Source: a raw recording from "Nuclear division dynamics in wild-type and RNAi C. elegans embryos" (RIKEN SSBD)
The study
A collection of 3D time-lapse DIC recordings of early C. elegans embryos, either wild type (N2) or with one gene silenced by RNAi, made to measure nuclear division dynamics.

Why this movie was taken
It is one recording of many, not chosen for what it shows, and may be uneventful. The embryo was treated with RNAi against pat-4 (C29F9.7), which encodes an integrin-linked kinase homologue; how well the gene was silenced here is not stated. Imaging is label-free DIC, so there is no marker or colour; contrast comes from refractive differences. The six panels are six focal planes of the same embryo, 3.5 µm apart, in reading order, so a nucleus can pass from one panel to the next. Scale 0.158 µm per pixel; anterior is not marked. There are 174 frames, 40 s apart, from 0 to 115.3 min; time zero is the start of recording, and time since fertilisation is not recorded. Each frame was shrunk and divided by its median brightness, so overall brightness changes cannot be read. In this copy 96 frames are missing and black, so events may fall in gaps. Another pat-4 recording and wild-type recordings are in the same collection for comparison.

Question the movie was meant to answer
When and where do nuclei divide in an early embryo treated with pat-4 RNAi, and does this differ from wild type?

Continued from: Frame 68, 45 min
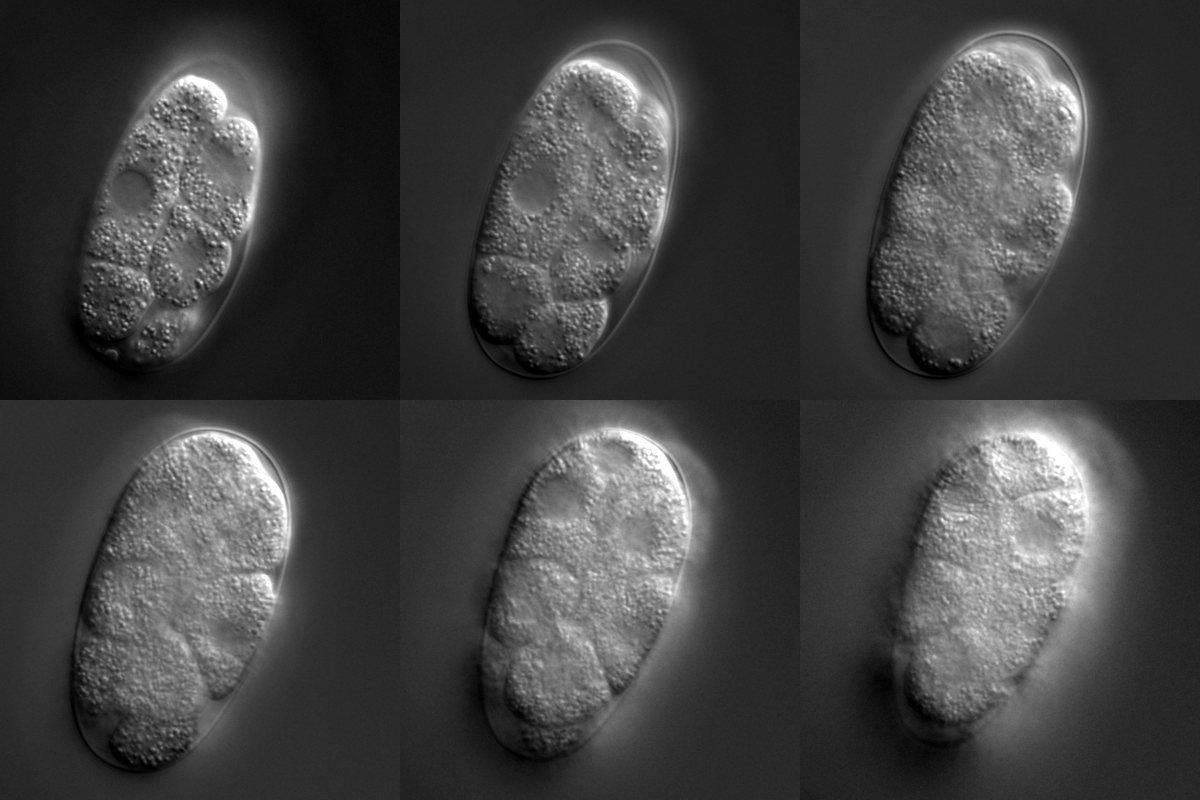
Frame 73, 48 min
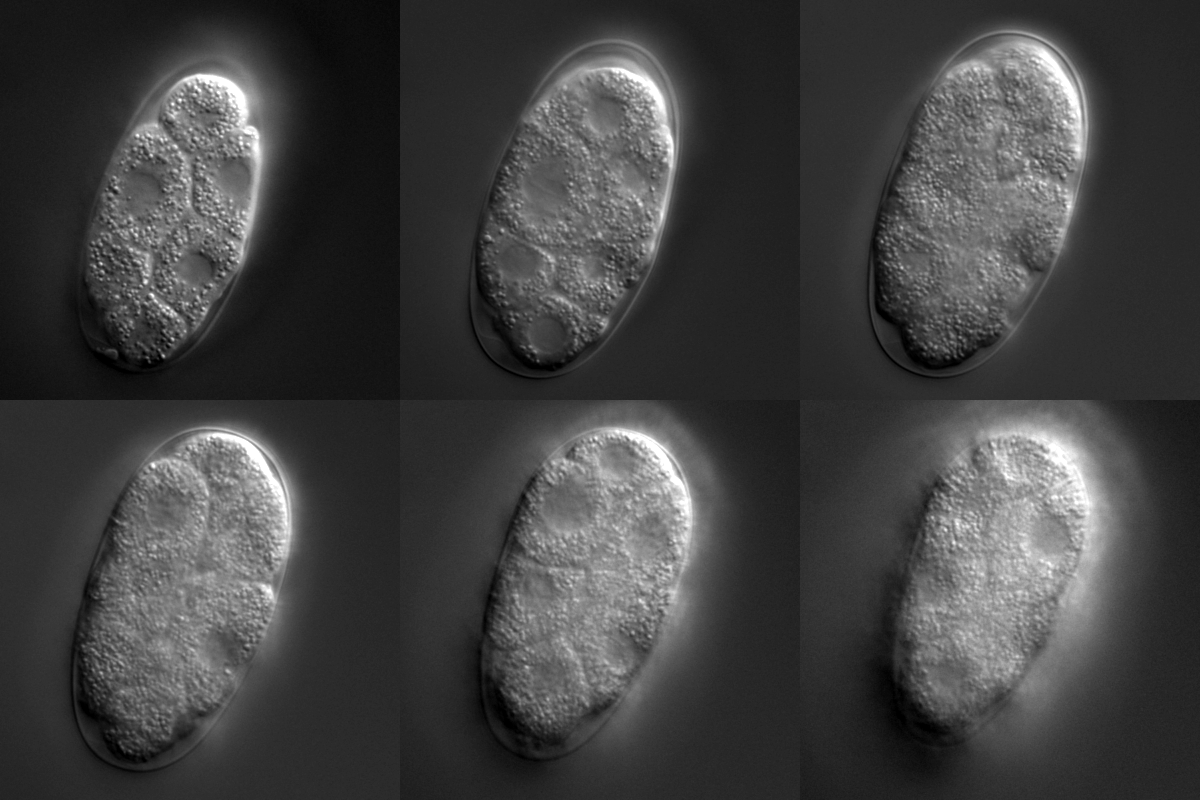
The AB and EMS lineages are in opposite phases: the new AB cells are settling into interphase while MS enters mitosis. In the shallow planes, the diffuse clear zones of the anterior and dorsal AB cells have become round, sharper nuclei. The shallow lobe at the posterior end, tentatively an ABp descendant, now has one too. Nuclear re-formation in these separate cells strengthens the reading that the AB round was completed here. The anterior cells are also flattening against one another as their clefts close, probably because cortical tension falls after cytokinesis and adhesive contacts spread.

MS still has a crisp nucleus at 46 min. By 48 min it holds a larger, blurred clear zone without a rim, indicating nuclear envelope breakdown; no spindle axis is resolved yet. Its rounder posterior edge fits mitotic rounding. E, the probable deep ventral-posterior cell, has an enlarged nuclear area but no certain breakdown, and the presumptive C nucleus persists. MS following the AB round fits wild-type order, with no clear pat-4 effect.

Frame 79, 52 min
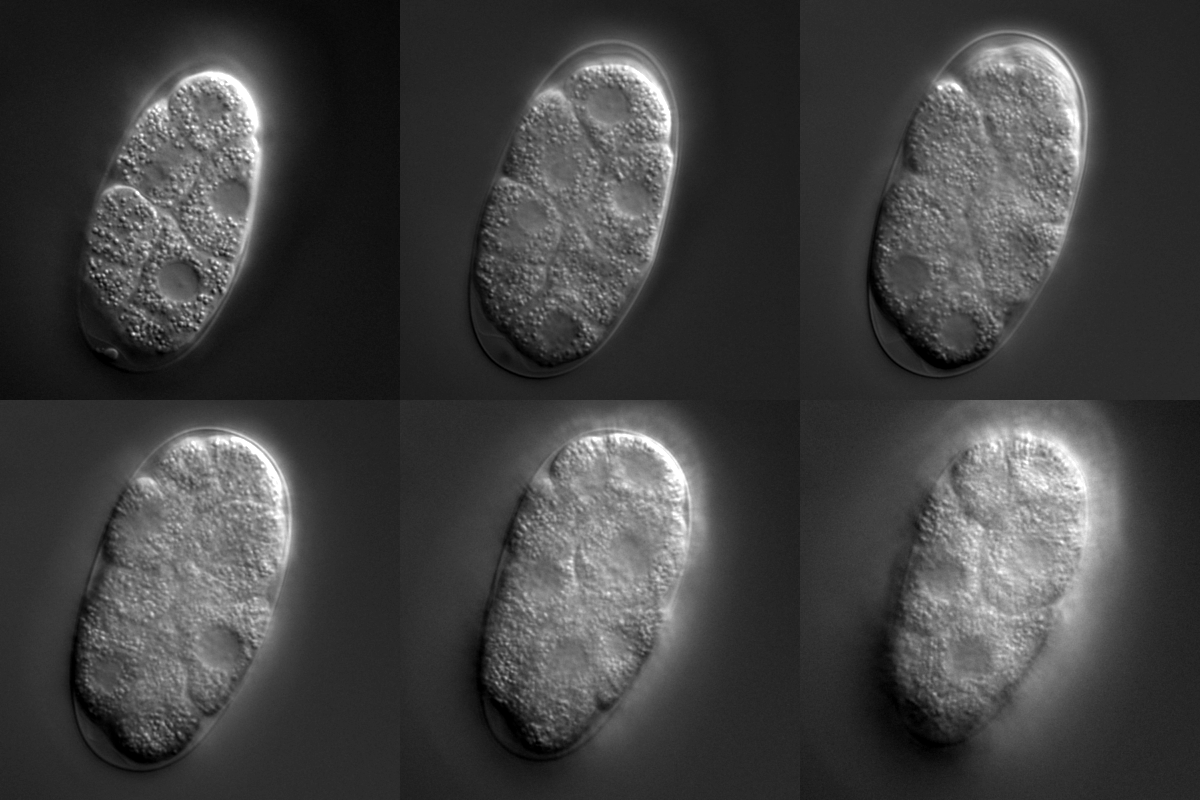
MS and then E have divided, while the surrounding AB cells continue through interphase. By 51 min a deep ventral cleft separates two cells where MS held one diffuse clear zone at 48 min. They are probably MSa and MSp, lying roughly anterior-posterior, and by 52 min each contains a rounded nuclear area, so envelopes are re-forming. The anterior one, MSa, bulges into the shallowest plane with a curved, still-tense edge. Anaphase itself fell in the gap.

E follows within a minute or two, the order expected in wild type. Its enlarged deep nucleus at 48 min has been replaced at 51 min by a broad, rimless clear zone. By 52 min one rounded cell bulges at the ventral side of the middle planes and another has appeared deeper, beside the posterior tip; these are probably E's daughters.

In the deepest plane the large dorsal-posterior cell, C, has also rounded and its nucleus has blurred, so it is probably entering mitosis next. The shallow AB nuclei have sharpened, and the posterior-dorsal one has clearly enlarged, consistent with continued nuclear import. No pat-4 effect is evident.

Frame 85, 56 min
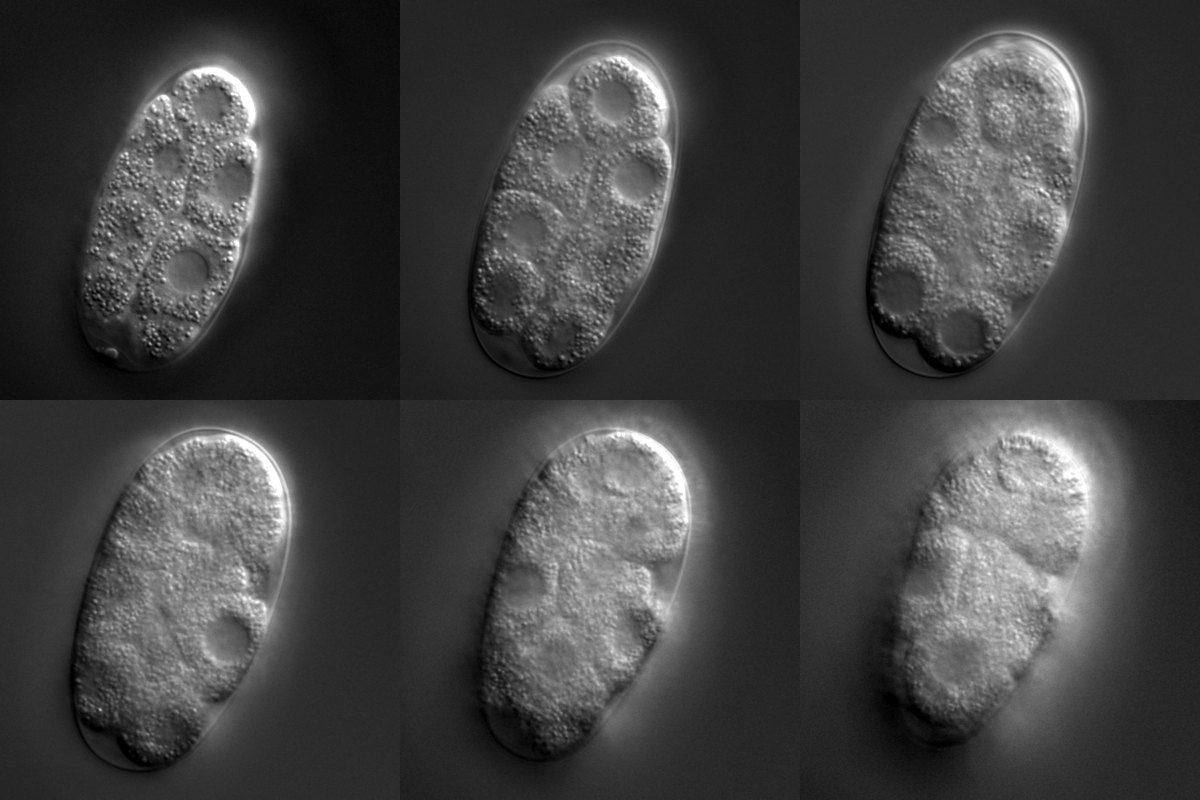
The daughters of MS and E have settled into interphase, C is dividing, and the AB cells are approaching their next mitosis. MSa has lost its bulging curved edge and has a sharp, round nucleus, consistent with cortical relaxation and nuclear import. One E daughter, probably Ea, re-forms a small crisp nucleus against the ventral surface at 54–56 min, while the other lies deeper and more posterior.

In the deepest plane C's nucleus has gone by 54 min, and by 56 min an oblique cleft bounds its territory, as expected for a cell in late mitosis; its daughters are not yet clearly separated. Division of C after MS and E matches wild-type order.

At the anterior end a cleft opened at 53 min and deepened by 56 min between two AB sisters that had already separated by 45 min. Their nuclei have enlarged but remain intact, and other AB nuclei are also large, so this is repacking or rounding before mitosis. No pat-4 delay is evident.

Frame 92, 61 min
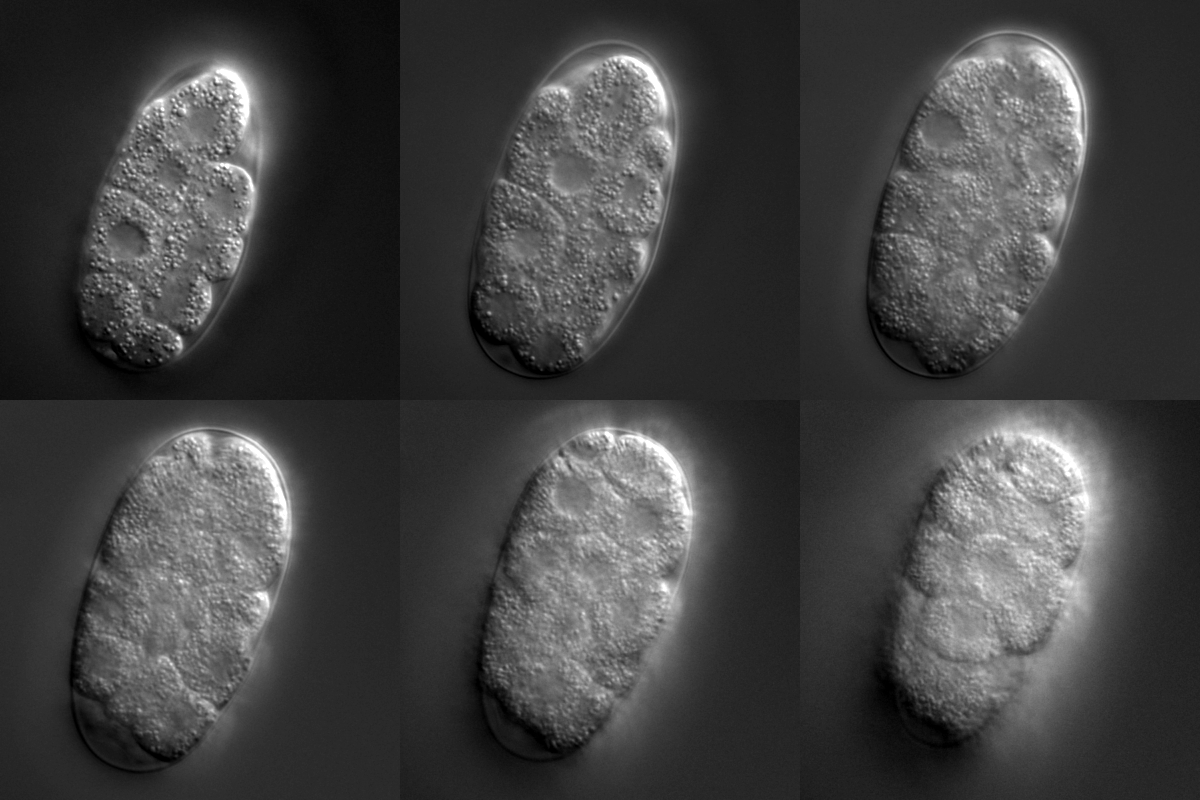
The AB lineage has very probably completed another round of division in about three minutes, while MS and E daughters stayed in interphase. At 58 min most large nuclei along the dorsal side and at the anterior end were still intact, though the two deep ABpl daughters were enlarging and losing their sharp rims. By 61 min those nuclei are gone, and several smaller, tightly curved cells with faint or irregular clear zones occupy the same regions. That fits new daughters still under cortical tension with nuclei just re-forming. If all eight AB cells divided, there are now 16, though individual sisters cannot all be traced through depth.

The ventral nuclei of MSa and MSp remain crisp. So does the probable Ea nucleus just posterior and deeper, about 6 µm from the embryo's surface, and a second one, probably Ep, has become round about 7 µm deeper. E's daughters thus sit out a round in which every neighbouring AB cell seems to divide.

An oblique boundary at 61 min separates Ep from a nucleated dorsal cell, probably a C daughter, so C's division has finished too. Near-synchronous AB division looks wild type.

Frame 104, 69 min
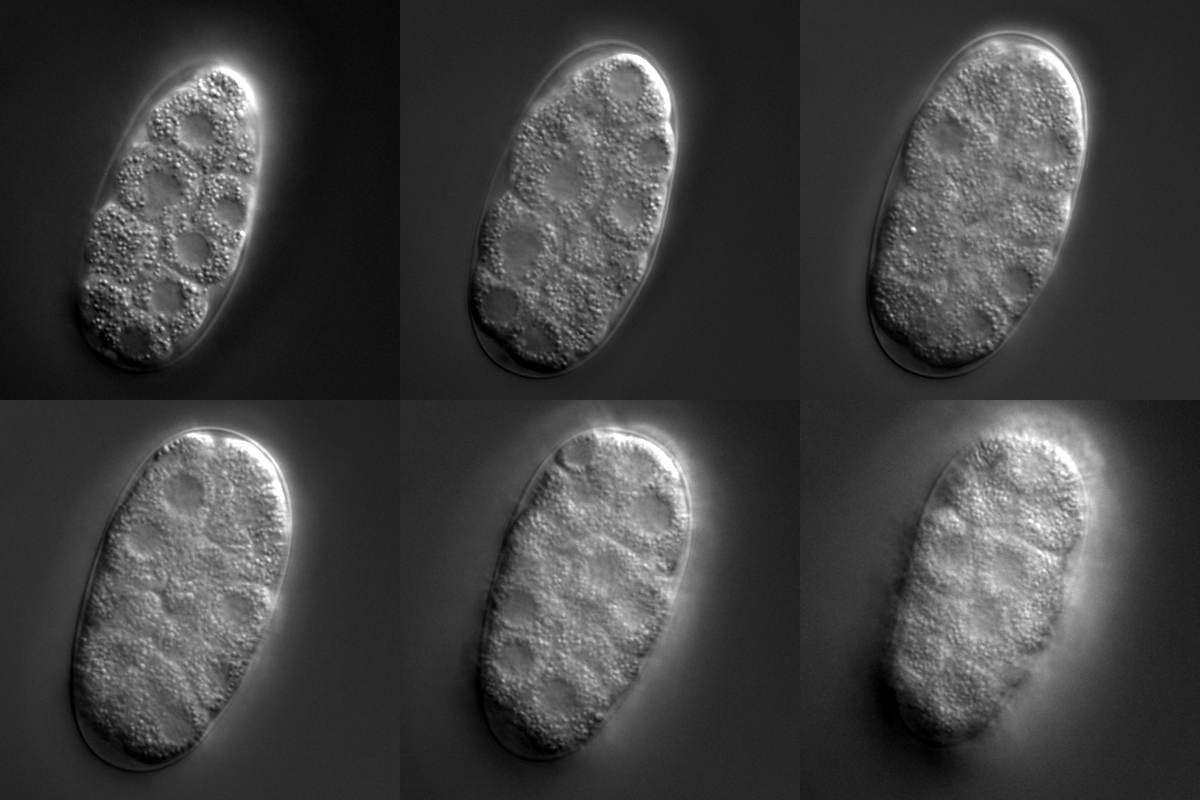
The AB lineage is in interphase together, while two ventral cells, probably MSa and MSp, now appear to be entering mitosis. At 62 min many dorsal and anterior cells still held faint clear zones between open clefts. By 67 min those cells have small, round, crisp nuclei and have flattened into a smoother embryo. This strengthens the reading that the AB round finished before 61 min, and fits falling cortical tension and spreading adhesion.

Both ventral cells still have large nuclei at 67 min. By 69 min the more anterior one has rounded and lost its nucleus from the shallowest plane, keeping a clear zone just deeper, and its neighbour's nucleus is broader and blurred. This suggests prophase or envelope breakdown, although a shift in depth could contribute. Entry roughly 18–20 min after MS divided would fit wild type.

The two probable E daughters keep crisp nuclei, about 7 and 9 µm from the nearest surface in their middle planes. The deeper one has risen by about one plane since 61 min. Two deep dorsal-posterior nuclei, probably C's daughters, have become distinct. A clear inward movement of Ea and Ep cannot yet be identified, and no pat-4 effect is evident.

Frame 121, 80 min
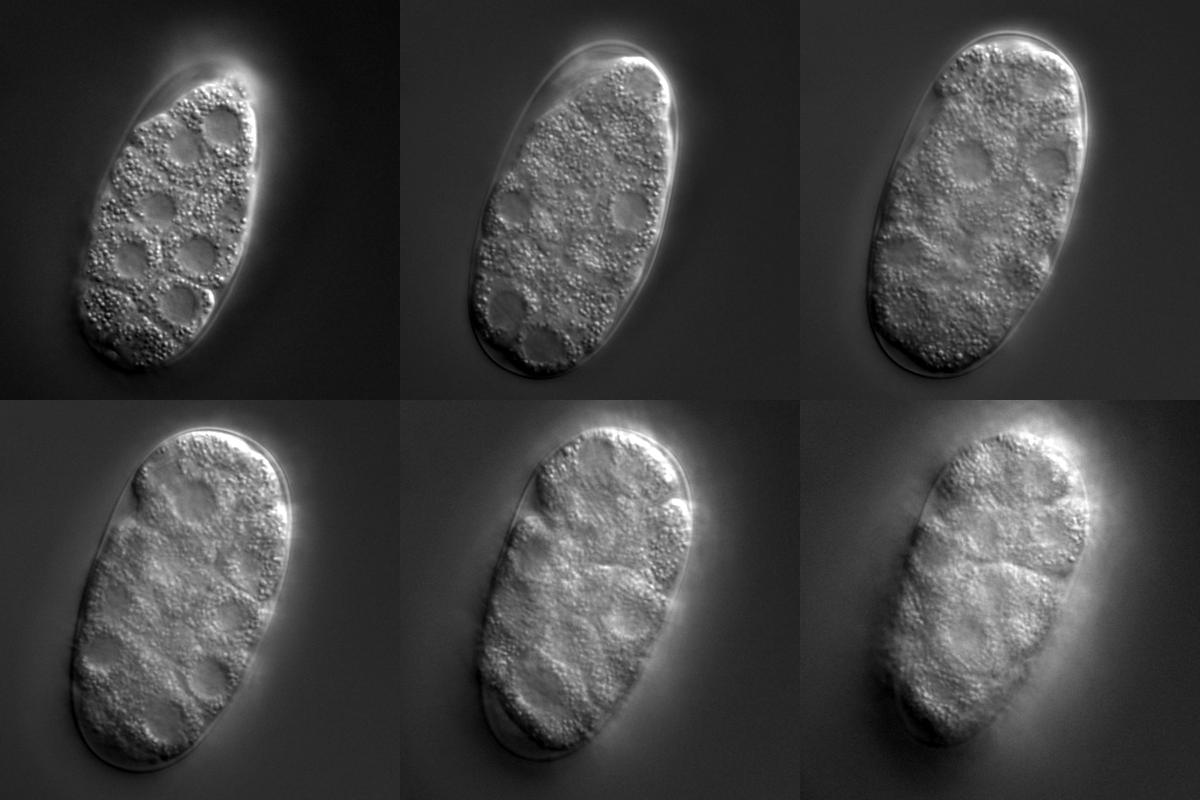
MSa and MSp divide, C's daughters follow, and the two E daughters start to move inward. At 70 min both MS cells hold clear zones stretched roughly along the long axis, as in anaphase; by 71 min clefts separate four rounded ventral cells, and by 75–80 min smaller nuclei have re-formed and enlarged there. This comes about 21 min after MS divided, close to the 22–24 min known for MSa and MSp (PMC4152275).

Two deep dorsal-posterior nuclei, probably Ca and Cp, are large and distinct at 75 min, blur by 77 min and are gone by 78 min. Clefts then open around them, and new boundaries cross the deepest plane by 80 min. AB nuclei elsewhere remain intact, so this is probably the C lineage dividing ahead of AB, about 23 min after C itself.

The E daughters' nuclei stay large and crisp. Ea's moves from about 7 to 12 µm from the embryo's surface between 71 and 80 min, and a cleft opens at the ventral side near it. In wild type, Ea and Ep internalise from the ventral surface at the 26-cell stage (PMC3583717), which fits this stage. Apical actomyosin constriction probably contributes but is not visible here. No clear pat-4 effect is evident.

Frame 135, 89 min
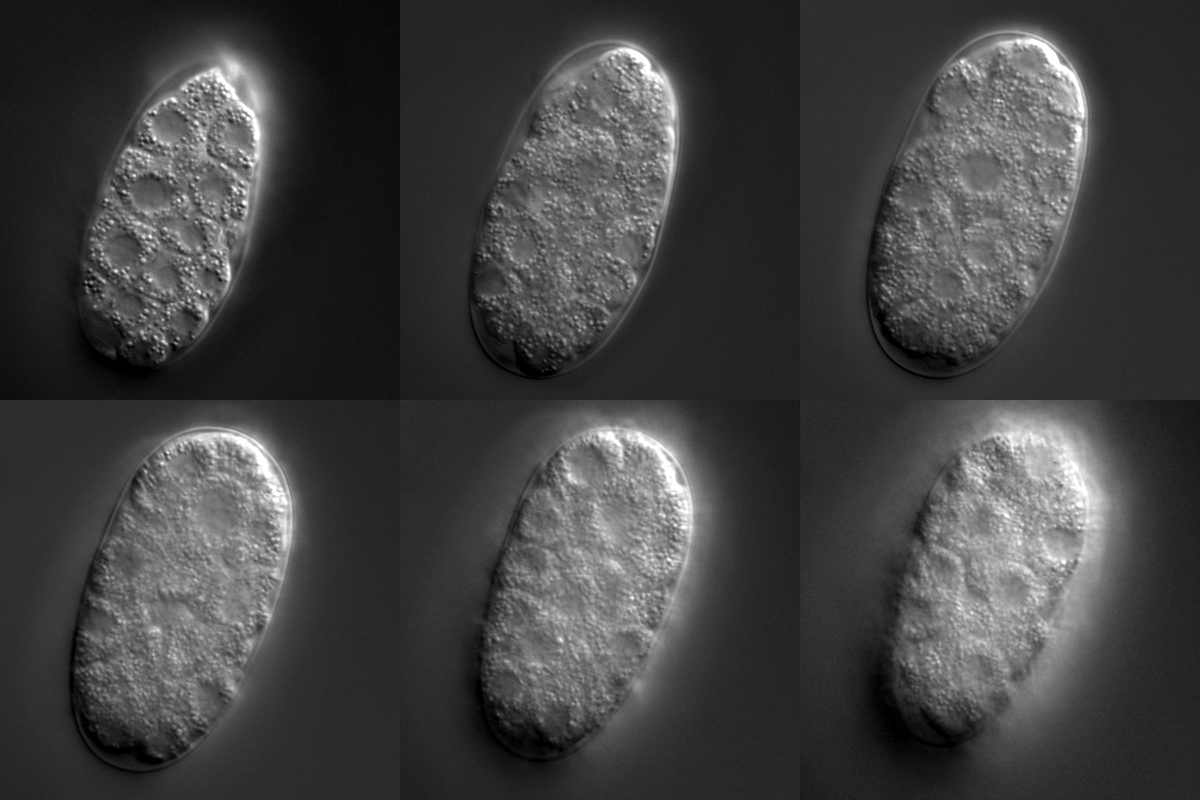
The AB lineage has very probably gone through its round to about 32 cells, while the two E daughters stay in interphase and complete their move into the interior. By 83 min clefts open around shallow cells as they round, and many peripheral and deep nuclei blur. At 85 min much of the deep cytoplasm lacks crisp nuclei, fitting widespread mitosis. By 89 min more numerous, smaller nuclei crowd the shallowest plane, and new ones appear between clefts in the two deepest planes. If all 16 AB cells divided, there are now 32, though sisters cannot be traced. A cycle of roughly 25 min fits the gradual lengthening in wild type.

The two large nuclei in the middle planes are probably those of Ea and Ep, followed almost continuously from their re-formation. By 85 min both lie about 14 µm from the nearest surface, compared with about 7 and 9 µm at 71 min, and they stay crisp through the AB round. This is a gastrulation movement. In wild type these cells have a prolonged cycle (PMC4152275) and internalise with contractile flows at their outer surface (PMC3583717); the contraction itself cannot be seen in this recording. No clear pat-4 effect is evident.

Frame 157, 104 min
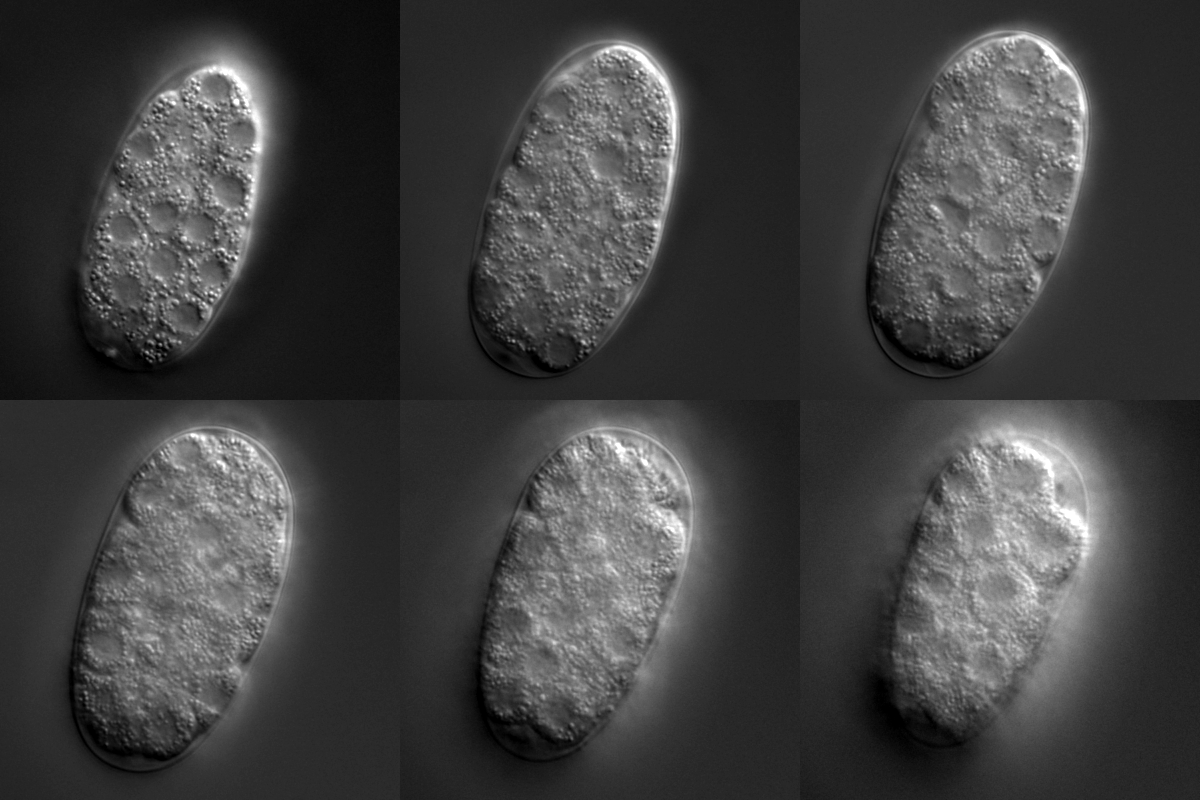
The internalised E daughters probably divide, then MS granddaughters, so lineages now divide at separate times between the AB rounds. One large interior nucleus has faded by 91 min and the other by 93 min. From 94–97 min smaller nuclei appear nearby, including a pair at nearly the same posterior position but about 7 µm apart in depth, as expected if an E daughter divided left-right. That gives Ea and Ep a cycle of about 40 min, matching the 40–42 min known in wild type (PMC4152275) and about twice that of the MS daughters.

In the shallowest plane two ventral cells, probably MS granddaughters, lose their crisp nuclei by 94 min, and by 97 min clefts and smaller nuclei replace them. At 99–100 min a deep ventral cleft runs inward beside a tightly curved cell and joins the clear, angular space seen among interior cells at 94 min; by 104 min only an inner wedge remains. It is probably intercellular space opened as cells round and rearrange.

Deep dorsal-posterior cells become strongly lobed by 104 min. They lie where C's daughters divided, and their nuclei persisted through the last AB round, so they are probably C descendants rounding before mitosis. No clear pat-4 effect is evident.

